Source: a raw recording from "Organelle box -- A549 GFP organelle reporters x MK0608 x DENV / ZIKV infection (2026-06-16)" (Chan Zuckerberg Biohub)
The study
Live human lung adenocarcinoma A549 cells carrying one GFP organelle marker and one mCherry virus reporter are imaged with or without dengue or Zika virus, and with the viral replication inhibitor MK-0608 or its solvent DMSO.

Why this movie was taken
It is one of 16 fields from well C4 (Zika virus plus DMSO vehicle), collected for comparison with uninfected and MK-0608 (30 uM) wells; fields of one well may overlap and are not independent replicates. Top left: GFP-SEC61B, an endoplasmic reticulum marker (archive maximum projection, perhaps not the cells' whole depth). Top right: label-free phase, one plane. Bottom left: mCherry pAL17, a Zika translocation sensor; from general knowledge, not the record, such sensors are anchored in the endoplasmic reticulum and move into the nucleus once cut by the viral protease. Bottom right: merge, GFP green, mCherry magenta. Spinning-disk confocal, 0.353 µm per pixel. Only 4 frames, at 0, 6, 12 and 18 h after the first; filming began a few hours after virus was added, dose not given. Cells can move, divide or detach unseen between frames. Fluorescence is shown at gamma 0.7 with fixed contrast; the brightest parts can saturate. Bleaching, drift and focus are uncorrected.

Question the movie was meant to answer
Do the distribution of the Zika sensor, the endoplasmic reticulum marker and the cells' appearance change over 18 h in this virus-exposed, vehicle-treated well, and if so, when and in which cells?

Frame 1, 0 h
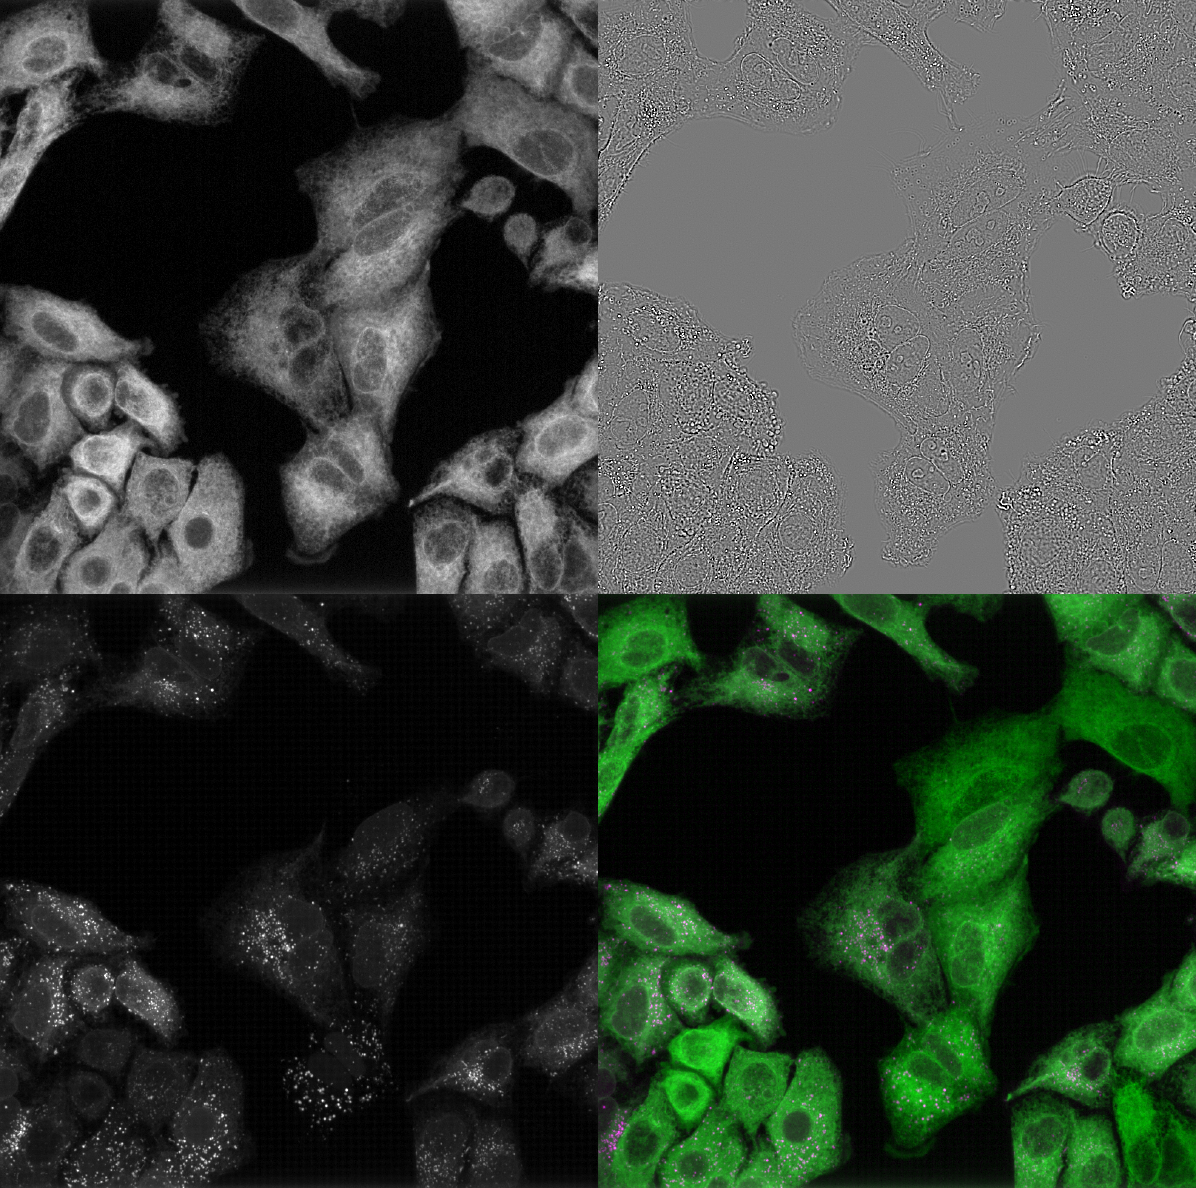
These A549 lung epithelial cells carry SEC61B, a subunit of the protein-conducting channel in the endoplasmic reticulum (ER) membrane. In other studies, Zika translates its genome into one polyprotein at the ER, where the viral NS2B-NS3 protease helps cut it up, and then folds ER membrane into replication compartments, often gathered beside the nucleus. The sensor should be held at the ER until that protease frees its mCherry part to enter the nucleus, so a nuclear rise would report viral protease activity, not merely contact with virus. With only DMSO present, replication is free to proceed.

At the first frame, the cells show no clear sign of advanced infection. SEC61B spreads as a fine network through the flat cells and rims their nuclei, with no obvious dense ER mass beside them. The sensor is a weak haze plus bright cytoplasmic puncta, and no nucleus stands out above its cytoplasm. The puncta are probably sensor in endosomes or lysosomes, where mCherry resists degradation, or aggregates; they do not show cleavage. Sensor level differs greatly between neighbours, so weakly expressing cells could hide a response. Most cells are spread in islands with open space between them; two small, rounded cells may be dividing, poorly attached or stressed, and cannot be assigned to infection.

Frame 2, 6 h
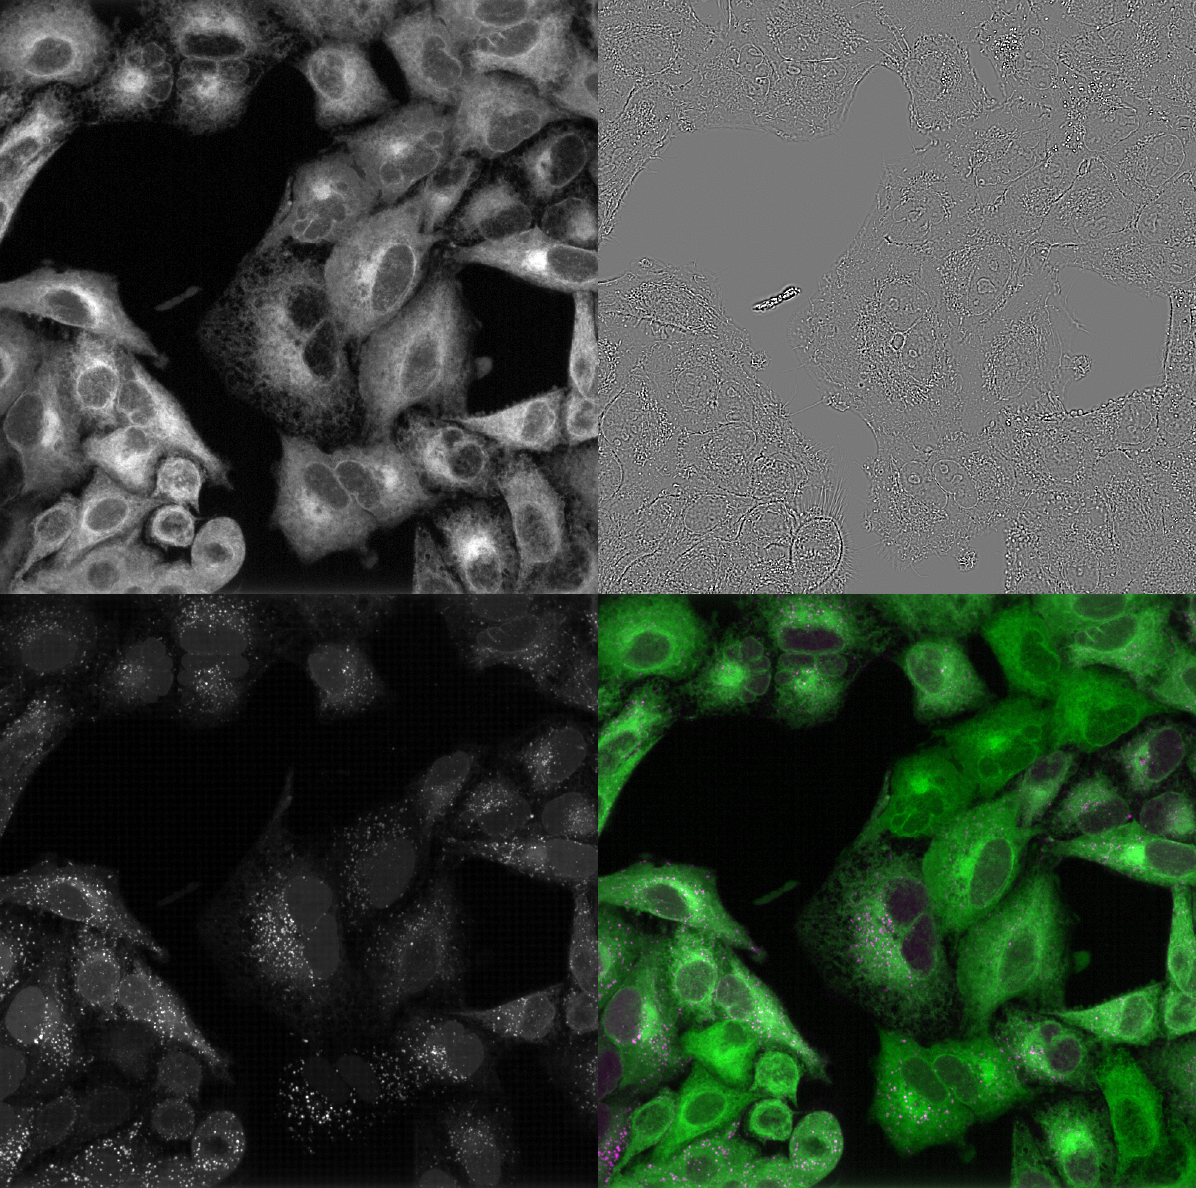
Viral protease has probably become active in a good share of the cells during these 6 h. The sensor's mCherry now fills some nuclei more strongly than the nearby cytoplasm, most clearly in the large binucleate central cell, whose nuclei did not clearly exceed the cytoplasm beside them before. Similar nuclei appear in the left island and among cells to the upper right: 7 of 16 sampled nuclei exceed nearby cytoplasm by more than 1.3-fold, against none of 12 at the start. None of 12 uninfected nuclei measurable at this time do. The excess is still modest, and the cytoplasmic puncta remain.

The ER is reorganising too: SEC61B gathers beside the nucleus in several cells, some with indented or lobed nuclei curving around it. This fits Zika replication compartments, beside which nuclei turn concave in other cells (PMC8699624), though SEC61B does not mark them directly and uninfected A549 cells can also have lobed nuclei. Some cells with gathered ER but little sensor show no clear nuclear rise, so weak reporter expression probably hides cleavage there.

Other cells keep a spread ER, so the response is uneven. The culture still divides: at the left island's lower edge a cell has rounded on retraction fibres, with a chromosome-like plate at its centre that excludes both ER and sensor, so its rounding is mitosis, not damage. There is no widespread death.

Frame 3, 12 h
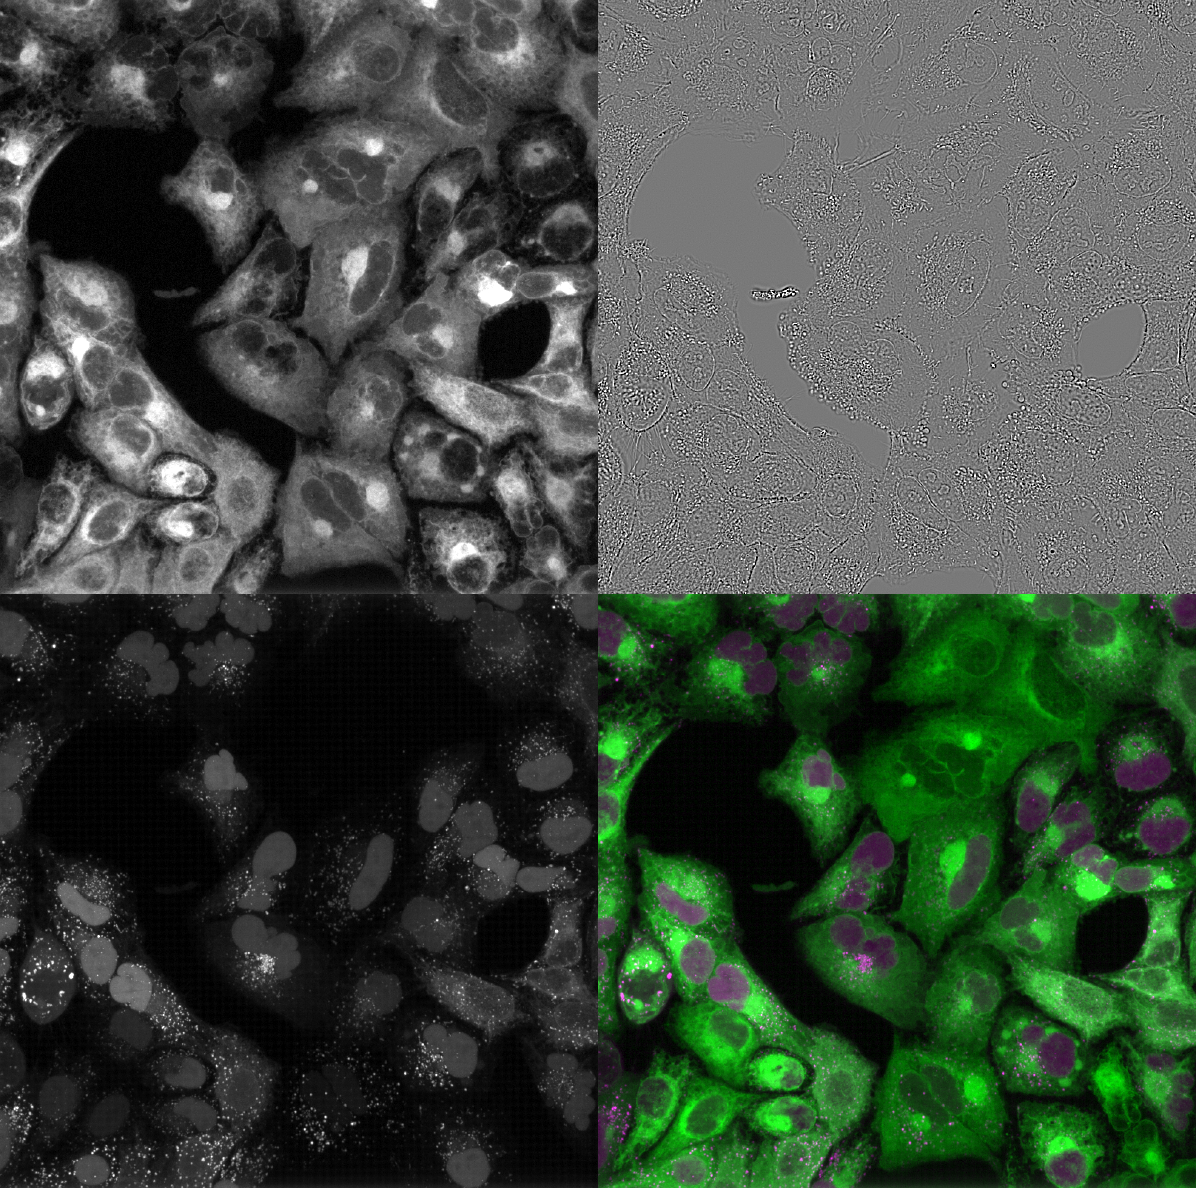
Infection has probably advanced in most of the field, with viral protease activity and ER remodelling rising together. Sensor mCherry now fills nuclei clearly above the cytoplasm in most cells that express it (11 of 14 sampled, with a median excess of almost fourfold), including left-island cells that showed little excess at 6 h. The earlier perinuclear haze of SEC61B has condensed into compact, very bright masses, which the uninfected field lacks at the same time. In the cell just right of centre, a diffuse ER crescent became one dense body, and the once oval nucleus now narrows against it as its mCherry rises. Such masses probably contain replication membranes, and their bulk may help deform nuclei, though some lobing occurs without virus.

The response remains uneven. A few spread cells keep sensor in the cytoplasm without nuclear excess, arguing against a field-wide shift. Two neighbours with separate ER masses may have fused into one multinucleate cell, though overlap is possible; it has almost no sensor, so cleavage there is unreadable.

One left-edge cell has rounded and is most likely in mitosis. Rod-like chromosomes fill a central zone that its ER avoids, and the sensor is spread through the whole cell with its coarse puncta ringing that zone, as in dividing uninfected cells. With the nuclear envelope open, released mCherry cannot stay nuclear, so the sensor cannot score cleavage in it. A dense ER mass persists beside the chromosomes, so a cell with remodelled ER can apparently still enter division. Most other cells remain attached.

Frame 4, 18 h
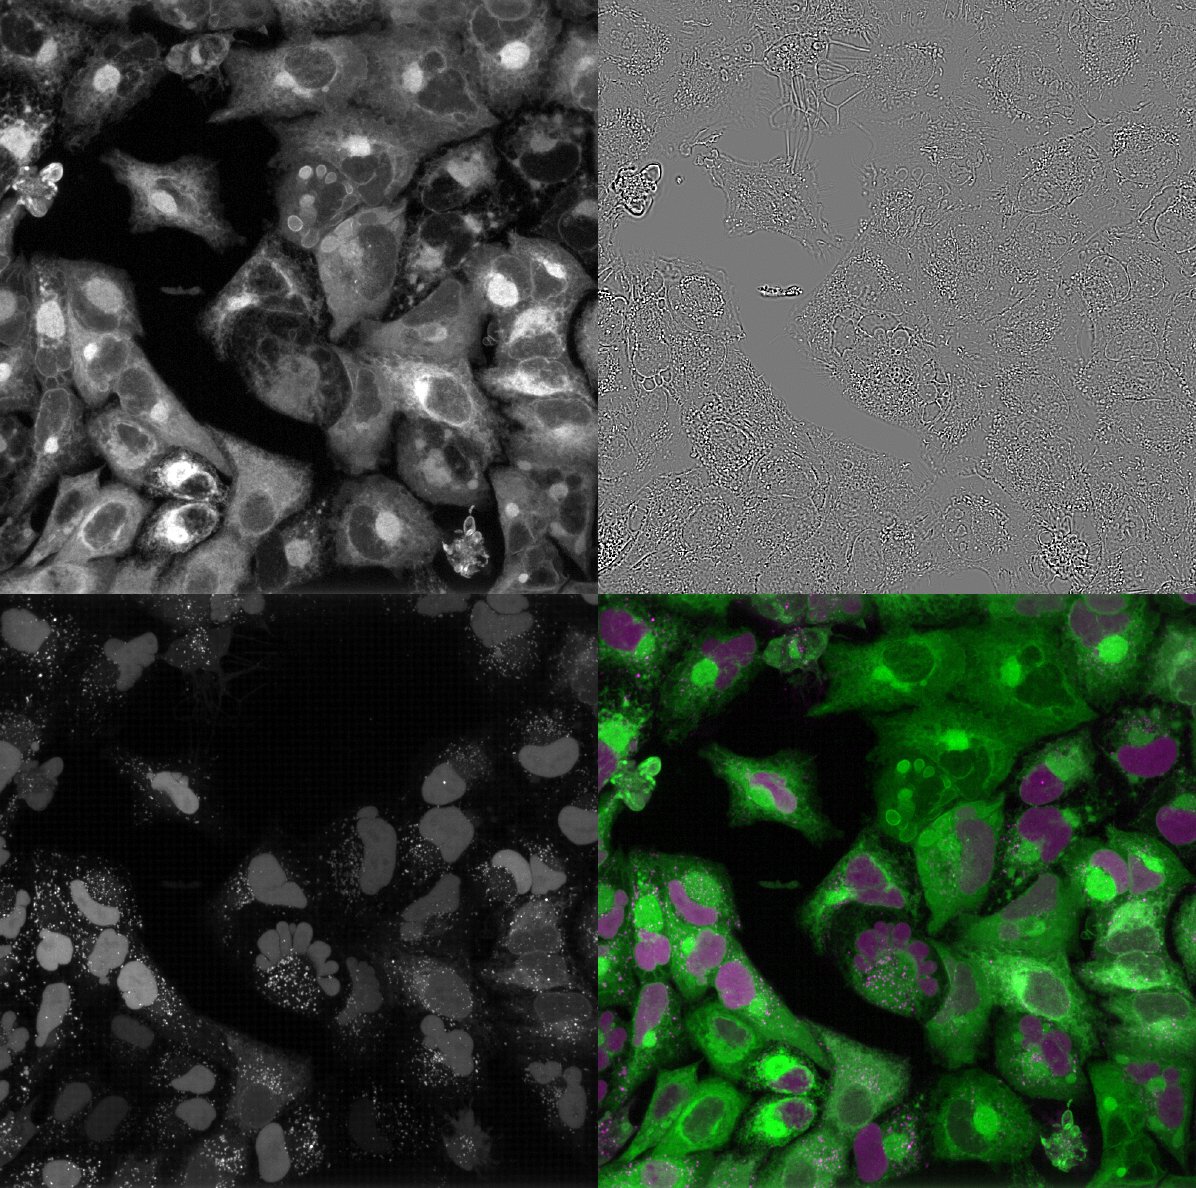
Infection has probably reached a damaging late stage in some cells, while sensor freed by viral protease stays in the nuclei of most others. Sensor mCherry has risen further in left-island nuclei, and one spread cell that held it in the cytoplasm at 12 h now apparently has a modest nuclear excess beside a newly dense ER. A spread cell at the island's lower end still shows none, so the response remains uneven.

The central cell's nucleus now forms an arc of lobes around a core packed with sensor puncta, suggesting that cytoplasmic reorganisation reshapes it. A dense ER body need not be permanent: the one just right of centre has loosened into several rounded parts, though its nucleus keeps the sensor. In the possible multinucleate cell, a sharp step in SEC61B level now separates one half, holding round SEC61B-bounded bodies, from the other with its compact mass. That favours two overlapping cells over fusion. The round bodies also show outlines in phase, so they are probably swollen or whorled ER.

Three cells have shrunk: two are blebbed, and an upper one has retracted along fibres. In all three the sensor fills the whole cell body rather than a nucleus, as expected if the nuclear barrier has failed, although mitosis could explain the upper, unblebbed one. Another field of this well also has blebbed cells, and the uninfected field shows none, so virus-induced death is plausible.

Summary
Zika makes its proteins at the ER and, in other studies, gathers ER membrane into perinuclear replication compartments (PMC10754076), while its protease cuts the polyprotein and, here, should free the sensor's mCherry to enter nuclei. At 0 h, SEC61B formed a spread network and no sampled nucleus clearly exceeded the cytoplasm beside it. By 6 h, the central binucleate cell and several others had modest nuclear mCherry, and SEC61B was gathering beside indented nuclei. By 12 h, most readable cells had nuclear sensor, many beside compact ER masses. By 18 h, left-island nuclei had brightened further and three cells had shrunk, two of them blebbed, yet most stayed attached. This order fits protease activity and ER remodelling rising together, with damage following in a minority. Cytoplasmic puncta persisted, as they do in uninfected cells, probably as mCherry that resists degradation. Cells also spread into open space and some divided, at 6 h and 12 h, so infection of the culture did not stop movement or mitosis; some identities between frames are uncertain.

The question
Yes, all three readouts change. Nuclear sensor excess (over 1.3-fold) appears in 0 of 12 sampled nuclei at 0 h, 7 of 16 at 6 h, 11 of 14 at 12 h and 12 of 14 at 18 h. ER gathering begins by 6 h and is compact by 12 h. Damage comes later, at 18 h; the cell rounded at 12 h is most likely mitotic. The response is uneven: a spread cell at the left island's lower end shows no nuclear excess, and weak expressers are unreadable. Six-hour gaps hide which change comes first. In an uninfected DMSO field, no measurable sampled nucleus shows the excess and no compact ER masses form through 18 h, and an uninfected MK-0608 field looks the same at 18 h. In two Zika plus MK-0608 fields both changes appear mostly at 12 to 18 h and are weaker, so the inhibitor delays them there without abolishing them. This supports dependence on replication, from only a few fields.

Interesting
1. The central cell's nucleus becomes an arc of lobes around sensor puncta by 18 h. Other infected cells have concave nuclei beside the viral ER compartment, where microtubules gather (PMC8699624), so pressure or pulling could shape it. One study found movement of Zika compartments independent of microtubules and actin (PMC10754076). Uninfected A549 cells also have some lobed nuclei, so the cause is a guess. Image microtubules, centrosomes and lamin, with and without nocodazole.

2. Compact SEC61B bodies form in cells with little sensor, and one loosens between 12 and 18 h. They may be reversible replication membrane. Tagged ER proteins can also stack ER by themselves, but the same marker forms no such bodies in the uninfected fields, which favours infection with fairly good confidence. Stain dsRNA and NS3, use electron microscopy, and add MK-0608 after they form.

3. An apparently multinucleate cell at 12 h has round SEC61B-bounded bodies at 18 h, when a step in SEC61B level divides it. Two overlapping cells, one with swollen or whorled ER, now fit better than fusion or failed division; confidence is low. Similar bodies in another field of this well, but not in the uninfected one, suggest a late infection effect. Mix cells with differently labelled nuclei, image every 10 minutes in three dimensions, and add a luminal ER marker.

